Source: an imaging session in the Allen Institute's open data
# Strong gratings quieten most interneurons in the upper visual cortex of a resting mouse

A strong visual stimulus is usually expected to recruit inhibitory neurons. In the upper third of a millimetre of this mouse's primary visual cortex, it mostly did the reverse. While the animal sat still, fast, high-contrast gratings lowered the activity of 86% of 567 inhibitory neurons and raised it in only 8%, most of them deep. Most of the cells were more active in front of an empty grey screen than during a stream of strong patterns.

The sign of the response was not a fixed property of a cell. About one interneuron in six was excited by a slow grating and suppressed by a fast one. When the mouse ran, the population's response to strong gratings turned from negative to positive, except at the highest drift rate. These interneurons had a standing activity that strong visual input lowered and that rose with body movement.

## The circuit and the experiment

Cortical interneurons inhibit one another as well as the excitatory pyramidal cells. Parvalbumin (PV) cells target cell bodies, and somatostatin (SST) cells target dendrites. Vasoactive intestinal peptide (VIP) cells inhibit SST cells and are inhibited by them in return. Layer 1, the outermost sheet, holds further types, among them NDNF cells, which inhibit the tips of pyramidal dendrites. A stimulus that excites one class can therefore silence several others.

This five-month-old female mouse expressed the calcium indicator jGCaMP8s in inhibitory neurons of all classes. Eight planes, each 400 µm wide and spaced from 40 to 320 µm deep, were imaged together 9.5 times a second for 63 minutes. They run from layer 1 to about the bottom of layer 2/3. The cells' molecular types are unknown, so every assignment of a type below is a guess.

The mouse had no task and was free to run on a disc. It saw 1,094 drifting gratings in eight directions, each lasting 2 s and followed by 1 s of grey. In one kind of block, contrast varied from 5 to 80% at a drift rate of 1 cycle per second (1 Hz). In the other, drift rate varied from 1 to 15 Hz at 80% contrast. Each block came twice, with six minutes of grey at half-time, and occasionally a grating was left out. The logged stimulus times ran 20 s early and were corrected from the cells' responses. Each trial's contrast and drift rate were inferred from its condition number, an order that the cells' rhythmic responses confirm for 1, 2 and 4 Hz.

Activity is given as ΔF/F, the fractional change in a cell's fluorescence. A response is the change from just before a grating to its last 1.5 s. The mouse ran for under 6% of the session, and visual results refer to the still animal unless stated otherwise.

## Strong gratings lower a standing level of activity

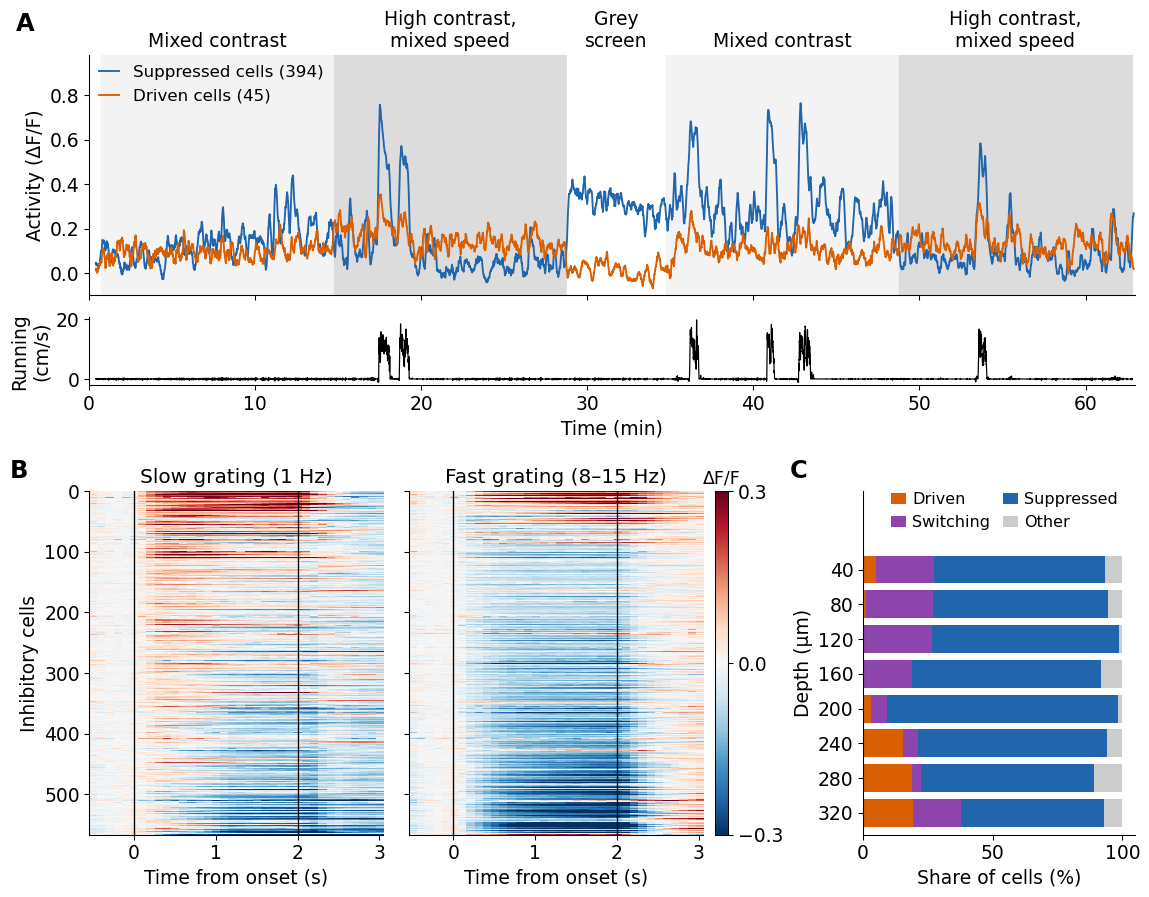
*Figure 1. A: two groups of interneurons and running speed across the session. B: every cell's response to 80% contrast gratings in the second half of the session, ordered by its responses in the first half. C: the groups at each depth.*

Gratings drifting at 8 or 15 Hz suppressed 489 cells and excited 45, lowering the population's activity by 0.09 on average. The fall began within about 0.2 s and deepened until the grating ended. Slow gratings of the same contrast suppressed 57% of cells and excited 24%. The pattern was highly repeatable: of 465 cells suppressed by fast gratings in the first half of the session, 462 fell again in the second.

Three groups make the responses easier to describe, although they are cuts through a continuum. The 394 "suppressed cells" fell during fast gratings and were not excited by strong slow ones. The 95 "switching cells" fell during fast gratings but rose during slow ones. The 45 "driven cells" rose during fast gratings.

The grey interval showed how much activity the gratings had been holding down. Suppressed cells climbed from 0.04 in the preceding five minutes to 0.32, while driven cells dropped from 0.14 to 0.01. Across the population, 77% of cells were more active on grey. The plateau sagged only from 0.37 in its first minute to 0.28 in its last, and the rise recurred in the few blank seconds that closed the session (0.06 to 0.24). Part of it may be a rebound from stimulation. The brief opening blank screen cannot settle this: ΔF/F was low then, but its baseline is unreliable so early, and the cells were about as bright as on the plateau.

The mesh of labelled axons and dendrites around the cells, the neuropil, also dimmed during fast gratings, by about 6%. That does not account for the result, because 78% of cells remained suppressed with the surrounding signal subtracted in full. The fall also began too quickly for the darkening caused by dilating blood vessels. Firing inferred from the calcium, a noisier measure, fell in 45 to 70% of cells, depending on the time window.

This is far more suppression than Bugeon and colleagues (2022, Nature) found among molecularly identified interneurons at similar depths. With half-second gratings, only their Sncg class was uniformly suppressed, and the other classes were mostly excited. Duration may explain some of the difference, since here the population first rose to a 1 Hz grating and only later fell. The rarely running animal and the coarser, faster gratings probably matter too. So may size: their gratings spanned at most 60°, whereas these probably filled the screen.

## A deep minority is driven by fast motion

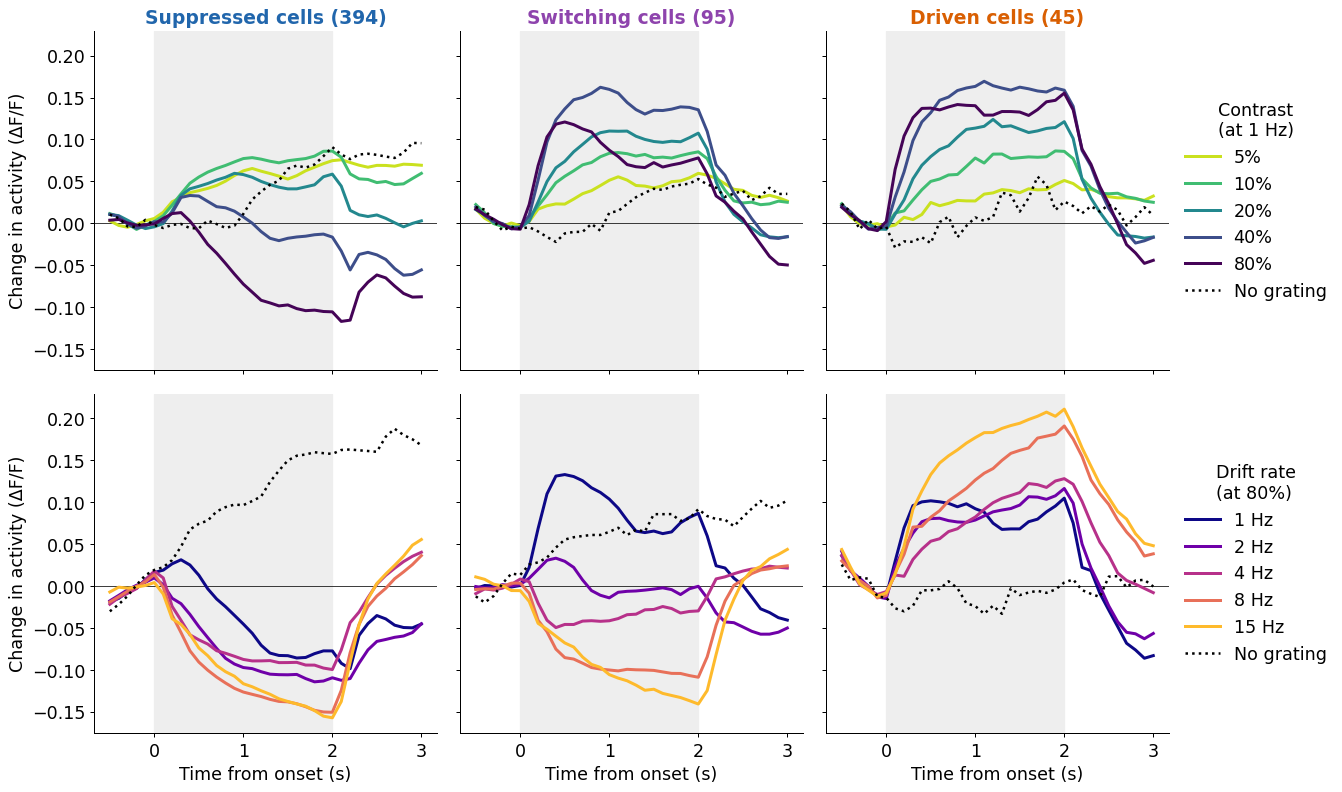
*Figure 2. Mean responses of the three groups to contrast (top) and drift rate (bottom). Shading marks the grating. Dotted lines show trials on which it was left out.*

Driven cells made up 18% of the interneurons at 240 to 320 µm (39 of 213) but under 2% of those above (6 of 354). There were none among the 157 cells at 120 and 160 µm. Their exact number depends on how the dimming neuropil is treated, ranging from 14 with no subtraction to 68 with full subtraction. Their deep position holds either way: 13 of the 14 lay at 240 µm or below, as did about three-quarters of the larger set.

These cells behaved as interneurons are conventionally expected to. Their response grew from 0.04 at 5% contrast to 0.16 at 40%, where it levelled off, and it doubled from 0.09 at 1 Hz to 0.18 at 15 Hz. Their calcium kept building throughout a fast grating.

They are probably SST or PV cells, which gratings almost always excite rather than suppress (Bugeon and colleagues). SST cells would be natural agents of the suppression. They inhibit VIP cells, and in auditory cortex they strongly inhibit layer 1 NDNF cells (Abs and colleagues, 2018, Neuron). A few deep cells with rising axons could thus quieten many cells above them.

Two observations count against the simplest form of that idea. Trials on which driven cells responded more were not trials of deeper suppression. The two groups fluctuated together (correlation 0.42), or independently once the neuropil was fully removed. Also, raising contrast from 40 to 80% greatly deepened suppression without increasing the driven cells' response. The suppressed cells may instead lose excitation, if strong gratings reduce the average firing of nearby pyramidal cells. Those were not recorded.

## About one cell in six changes sign with speed

Averaged over directions, switching cells responded with +0.09 at 1 Hz, zero at 2 Hz, −0.04 at 4 Hz and −0.11 at 15 Hz. In each cell's preferred direction, excitation survived one doubling more, falling from 0.20 at 1 Hz to 0.06 at 2 Hz and zero at 4 Hz. They also preferred moderate contrast, responding with 0.14 at 40% and 0.09 at 80%. Only 13 cells switched the opposite way, from suppression by slow gratings to excitation by fast ones. The group's size is loosely defined, since 47 cells qualified in the first half of the session and 105 in the second, but 72 to 94% of them kept both signs in the other half.

Switching cells formed 24% of the population at 40 to 160 µm, only 5% at 200 to 280 µm, and 18% at 320 µm. The upper and lower sets may well be different cell types.

Their excitation was selective and their suppression much less so. At 1 to 2 Hz, the response depended on direction in 83% of switching cells, against 20% at 8 to 15 Hz. Driven cells stayed selective at high speed (62%). The whole population identified which of eight directions had been shown on 87% of held-out slow trials and 56% of fast ones, where chance is 12.5%.

A plausible mechanism is that each switching cell sums two inputs. One is a tuned excitation from neurons that prefer slow motion. The other is a broad suppression shared with its neighbours. As the grating speeds up, the excitation fades and leaves the suppression exposed.

## Faint gratings briefly excite the cells that strong ones suppress

At 10% contrast, 80% of all cells rose above their preceding level. The suppressed group responded with +0.07 at 10%, zero at 40% and −0.08 at 80%. VIP cells are known to prefer low contrast and to be suppressed by high contrast, with SST cells showing the complementary tuning (Millman and colleagues, 2020, eLife). Here about 45% of the imaged interneurons individually showed the VIP-like pattern, a reliable rise at 10% and a reliable fall at 80%. That is probably too many to be VIP cells alone.

Only part of the rise was a response to the faint grating. When the grating was left out, the suppressed cells drifted upward by 0.04, about half as much, probably because they were still recovering from earlier gratings. The visual component came early. Between 0.3 and 1 s, a 10% grating lifted them 0.07 above the blank trials (standard error 0.02), and even 5% contrast added 0.05. By the end of the two seconds, the blank trials had caught up. There were only 13 such trials, so the split is rough. A faint grating seems to give these cells a brief push, and then to act mainly as a rest from stronger ones.

## Suppression outlasts the grating, and its release depends on speed

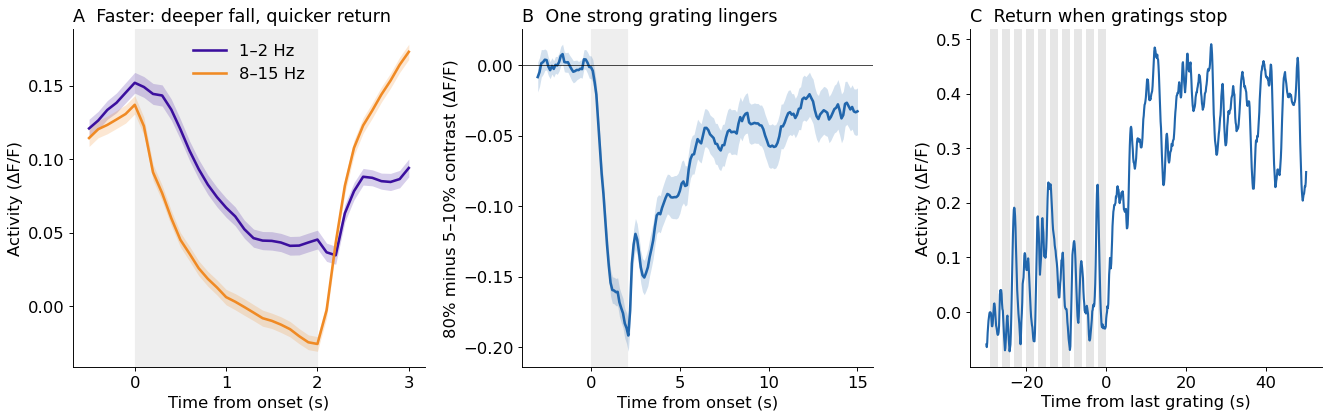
*Figure 3. Suppressed cells. A: activity during and after slow and fast gratings. B: the lasting effect of one 80% grating relative to a faint one. C: the transition to grey. Grey bars mark gratings (in B, only the first), and bands show standard errors.*

One slow, strong grating left a trace that survived the next stimulus. Compared with a faint grating, it held the suppressed cells 0.17 lower at its end, 0.14 lower a second later and 0.06 lower four seconds later. A small deficit remained at seven seconds. At the single transition to prolonged grey, the cells recovered with a time constant of about 4 s. With strong gratings arriving every 3 s, they stayed on average well below their grey-screen level, so the apparent baseline between them was itself a suppressed state.

Unexpectedly, deeper suppression was released faster. Fast gratings pushed the cells down to −0.02, yet within a second they were back at 0.15. Gratings at 1 to 2 Hz pushed them only to 0.04, but they then stalled at 0.09. The two time courses crossed about 0.2 s after the grating vanished. The higher level after fast gratings appeared in both halves of the session and individually in 69% of suppressed cells. The quick return also shows that a sluggish indicator cannot explain the slow one.

Two processes may be at work. One follows the stimulus, is strongest for fast motion and ends with it, perhaps with a rebound burst. The other is left behind especially by slow gratings and might be adaptation of the cells' excitatory inputs. Continued firing of the driven cells is an unlikely cause, because they were at their quietest just after slow gratings.

These effects lasted seconds and did not turn into habituation over the hour. The population response to fast gratings was −0.088 in the first half of the session and −0.096 in the second.

## Tiny twitches reach nearly every interneuron

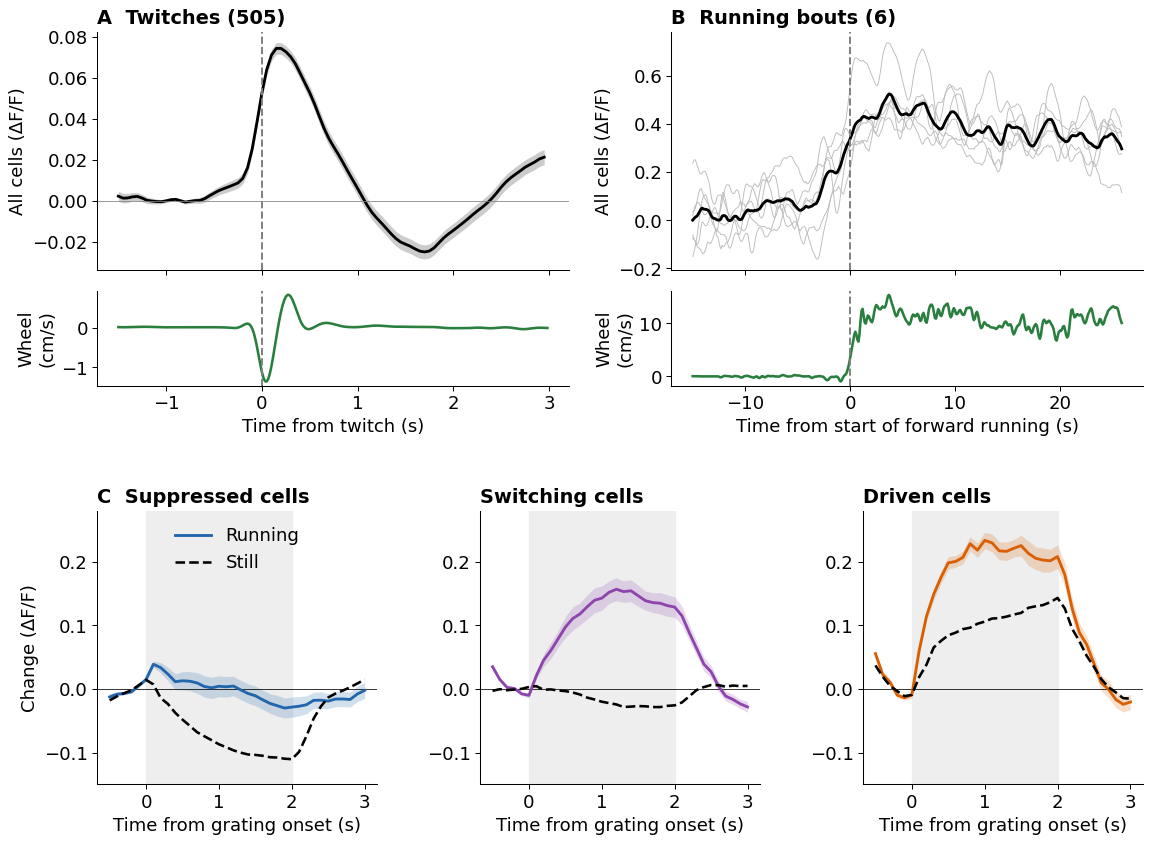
*Figure 4. A and B: population activity around twitches and running bouts, with the average visual response removed. Thin lines are single bouts. C: responses to strong gratings during running and at rest, with the same mix of drift rates.*

The resting mouse was not motionless. About nine times a minute, 505 times in all, it rocked the disc by roughly 2 mm for 0.4 s, almost always backward first. These twitches were not timed to the gratings.

Activity rose with them in 90% of cells and fell in 2%. The population peaked at 0.07 about 0.2 s after the movement began, then undershot at 1.7 s, late enough for dilating vessels to contribute. A tiny movement thus shifted these cells about as much as a faint grating did. The signal appeared at every depth and was similar in all three groups, however opposed their visual responses. It also occurred on the grey screen, at a smaller size.

The steep rise began about 0.1 s before the disc moved. That is only one imaging frame, so the cells were simultaneous with the movement or slightly ahead of it. Displacement of the brain is an unlikely explanation, since it should brighten some cells and dim others, and 74% still rose with the neuropil fully subtracted.

No pupil or eye measurements were available here. In other mice, similar back-and-forth wheel twitches accompany whisking and are followed by pupil dilation (Zimmer-Harwood and colleagues, 2026, Journal of Neuroscience). Axons that release acetylcholine and noradrenaline in cortex track such changes of state (Collins and colleagues, 2023, eLife). Each twitch therefore probably marks a short pulse of arousal. Consistent with a shared source, cells with larger twitch signals also gained more from running (rank correlation 0.49).

## Running reverses the population's response to all but the fastest gratings

The mouse ran six times, for 27 to 43 s at about 10 cm/s. Running raised mean activity by 0.40, about four times the size of the response to a fast grating, and 72% of cells rose in all six bouts. Suppressed cells gained 0.45 and driven cells only about 0.1.

The population was already 0.18 to 0.33 above its earlier level in the second before each run. This looks like anticipation, but the mouse had begun shuffling on the disc 2 to 4 s earlier, and once 10 s earlier. Before that first shuffle, five of the six bouts showed no build-up. The cells accompanied the first movements rather than foretelling them.

Running also changed what a strong grating did. Across 31 running trials of mixed drift rate, gratings excited 211 cells and suppressed 78. Equally many matched trials at rest typically excited 30 and suppressed 289. The suppressed group's mean response shrank from −0.09 to −0.01, and switching cells went from −0.02 to +0.14. All three bouts that fell in these blocks agreed. A nearly saturated indicator could hide some suppression, but it could not reverse a cell's sign. The driven cells' response also grew, although about half of that gain vanished when the neuropil was fully subtracted.

The fastest gratings were the exception. During running, the population rose by 0.07 at 1 to 8 Hz but fell on all five 15 Hz trials, by 0.05 on average. On those trials the suppressed cells dropped by 0.10, nearly as much as at rest.

Locomotion is known to raise the activity of VIP, SST and PV cells together during visual stimulation (Pakan and colleagues, 2016, eLife). The reversal here would follow if running strengthened the visual excitation reaching these cells until it matched or outweighed the suppression. It rests on three bouts in one animal, and running cannot be separated from the arousal that comes with it.

## What the session suggests

In this resting mouse, strong visual input shifted activity from a large, widespread population of interneurons to a small, deep one. Contrast and speed set how far the shift went, and recovery took seconds. Movement pushed the other way, briefly with each twitch and powerfully with each run.

Whether pyramidal cells receive less inhibition as a result is unknown. Many of the suppressed cells may mainly inhibit other interneurons, and calcium imaging may under-represent fast-firing PV cells. One reading is that a strong stimulus changes which interneurons supply the inhibition, and that the animal's state decides how complete that handover is.

